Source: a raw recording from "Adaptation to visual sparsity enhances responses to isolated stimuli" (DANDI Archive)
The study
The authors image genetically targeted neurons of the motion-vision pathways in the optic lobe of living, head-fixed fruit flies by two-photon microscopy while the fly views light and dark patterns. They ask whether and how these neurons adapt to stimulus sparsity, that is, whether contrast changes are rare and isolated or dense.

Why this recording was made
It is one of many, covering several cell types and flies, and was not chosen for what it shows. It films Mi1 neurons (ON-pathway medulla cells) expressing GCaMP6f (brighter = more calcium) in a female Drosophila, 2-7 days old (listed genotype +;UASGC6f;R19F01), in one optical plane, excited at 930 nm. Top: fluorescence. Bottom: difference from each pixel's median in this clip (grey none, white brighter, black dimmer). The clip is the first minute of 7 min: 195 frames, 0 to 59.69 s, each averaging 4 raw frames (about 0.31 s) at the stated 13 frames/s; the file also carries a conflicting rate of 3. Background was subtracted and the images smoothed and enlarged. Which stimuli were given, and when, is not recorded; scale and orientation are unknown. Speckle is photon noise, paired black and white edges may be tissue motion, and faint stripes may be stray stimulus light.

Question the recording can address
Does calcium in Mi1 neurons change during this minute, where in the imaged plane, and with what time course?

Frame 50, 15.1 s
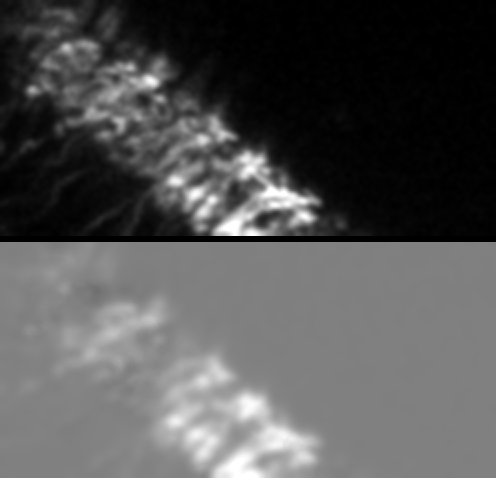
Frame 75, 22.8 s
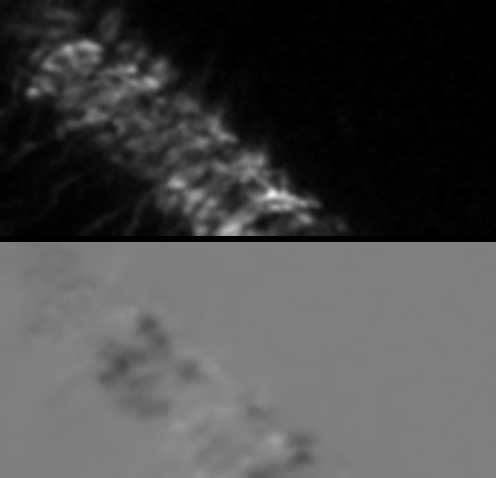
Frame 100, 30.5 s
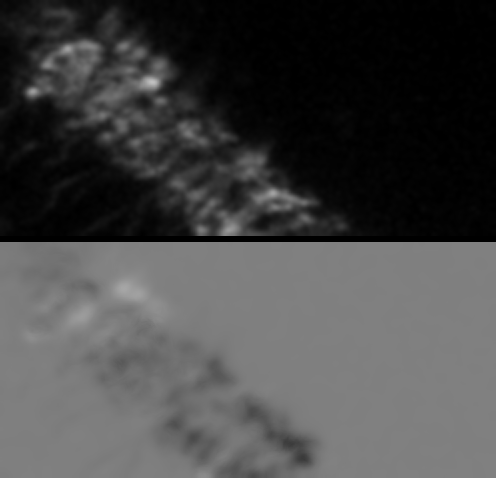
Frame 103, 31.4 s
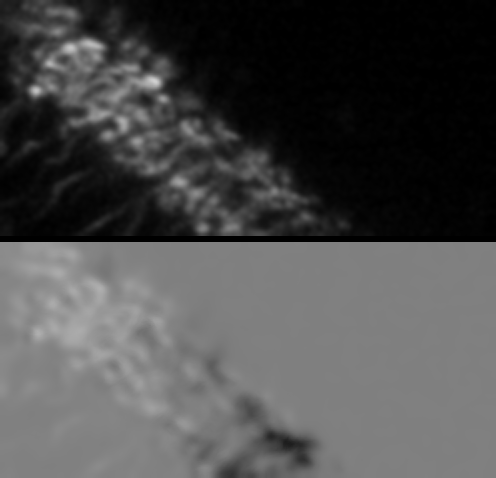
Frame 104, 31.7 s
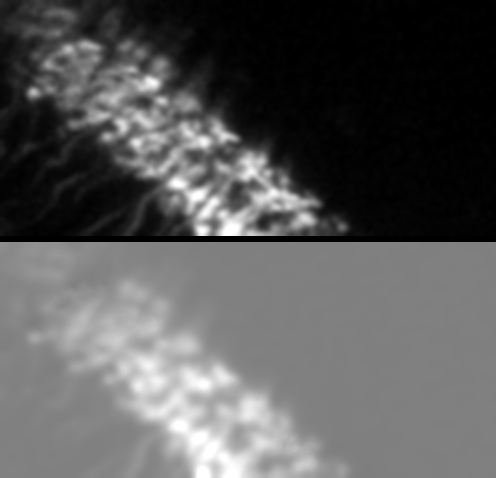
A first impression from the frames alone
Activity between sweeps mostly does not repeat at the sweep cycle. If sweeps recur every 24.3 s, intervening activity should recur too if it belonged to the same cyclic stimulus. Mostly it does not: the 9 to 13 s plateau has no equal at about 33 to 37 s, and the tip is bright at 51.1 to 52.6 s but not at about 27 to 28 s. One partial match exists, 33.8 and 57.8 s, with compact group high, mid-band low and a block near the tip high. The local blocks may therefore come from a second, non-cyclic stimulus such as sparse or dense noise, from gaze or state changes, or from intrinsic activity. This would separate two sources of Mi1 calcium in one recording.

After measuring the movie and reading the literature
Fly visual columns brighten unpredictably between repeating stimulus sweeps
In this fly, waves of calcium triggered by a repeating visual stimulus recur every 24.3 seconds and also appear in a second fly, but four of four local brightenings between waves that could be checked did not recur one cycle away; what causes them is untested.

Mi1 cells are columnar: each serves one point of the visual field, and neighbouring columns lie side by side along this band. The first reader claimed that activity between the large sweeps mostly does not repeat at the sweep cycle.

Limits first. Stimulus log, eye position and behaviour are absent, so the cause cannot be tested. Only one other fly saw the same sweeps, and the clip holds under two cycles after 20 s.

Seen: the band brightens about every 6.1 s; four sweep types recur every 24.19-24.34 s (five of five intervals), and fly 806 shows the same train. That they are edges or bars is inference.

Between sweeps, 8 local events after 20 s exceed 0.3 dF/F for at least three frames. Four have a clean partner one cycle away; none repeats. The other four have partners only inside the early plateau. At 24.3 s, sweep frames correlate at 0.78-0.82 and between-sweep frames at 0.23-0.27; with the population mean removed, 0.65 and 0.08. The raw between-sweep value still ranks high among lags (91st-97th percentile), so a weak cyclic part remains. The reader's two mismatches hold; the one match rests on one frame pair.

The reader's proposed cross-fly test could be run with one fly. Fly 806 predicts this fly's sweeps (cross-validated R2 0.52) but not its between-sweep activity (0.03). Against this, at a two-frame offset the local spread of the flies correlates at 0.41, above the null, and some of 806's weak events fall near events here. Chosen from 15 comparisons, this is a hint, but I lowered my confidence. Fly 806 has only 1 strong event to 8 here, so strong events are counted in one fly only.

The plateau is probably a start-of-protocol transient, weaker in 806, and not evidence of a second stimulus.

Could processing produce this? Averaging four frames cannot create second-long, column-shaped blocks, and background subtraction is uniform. The clip median does not matter here because events were measured from a between-sweep median. Excerpting does matter: one minute cannot reveal a longer cycle. Motion contributes: regressing xy shift removes the 41.5 s event and most of the 33.8-35.7 s one, but not the four testable events. z motion is unmeasured.

Nearest known work is spontaneous retinal movement that activates visual neurons (PMC10103069), so fly-private activity is not surprising in kind. Observation confirmed as 'mostly'; two sources partly supported; fly-private activity about 50%, cause unresolved.

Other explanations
1. Hidden stimulus shared by flies, or delayed local after-effects of sweeps: R2 0.03 against, the two-frame-offset result for. About 18%.

2. Non-cyclic stimulus seeded differently per fly: cannot be tested without the stimulus log. 806 having 1 strong event to 8 is against. About 12%.

3. Tissue or z motion: xy shift explains 3-28% of between-sweep variance; dx correlates up to 0.44 with bins. After regressing xy shift 7 events remain; all 4 testable ones survive, but the 41.5 s event and most of the 33.8-35.7 s event are lost. z motion not measurable. About 13%.

4. Cycle longer than 24.3 s: clip too short. About 7%.

5. Photon noise: rejected.

6. Gaze versus intrinsic activity within the favoured class: sweep timing too coarse to decide.

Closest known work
Nearest: PMC10103069 (opened, passages). Flies move the retina spontaneously, receptive fields shift with it, and sub-degree movements activate lobula-plate neurons. Same: visual neurons driven without a stimulus change. Different: electrophysiology of other cells. Left as new: column-shaped Mi1 calcium events, in one fly, cause unknown.

PMC3012687 (opened, passages): intrinsic modulation of left and right optic-lobe output with constant visual input. Different: electrodes, whole lobe, tethered flight.

PMC8371135 (opened, passages): GCaMP6f in Tm9 and others, traces filtered at a cutoff of about 0.1 Hz; retrieved passages do not describe between-stimulus activity.

PMC7485980, PMC3466426 (not opened; search results): serotonergic modulation of visual neurons; medulla ensemble imaging in blowfly.

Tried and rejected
Cross-fly sweeps without time offset: 0.50, versus 0.82 with one frame. Cross-fly from frame 20 on: 0.64, driven by the plateau. Raw lag correlation alone: misleading, small excess at 24.3 s that is not stronger than other lags once the mean is removed. Eye-shift test from sweep timing: too coarse. Quiet window of Mi1 863 as negative control: local SD 0.13 and 2 events, so not a clean negative. Cycle tests in Tm2, Tm1, L3: other protocols. My earlier statement that the events are nearly as large as sweeps is withdrawn: bin peaks and population means are not comparable.

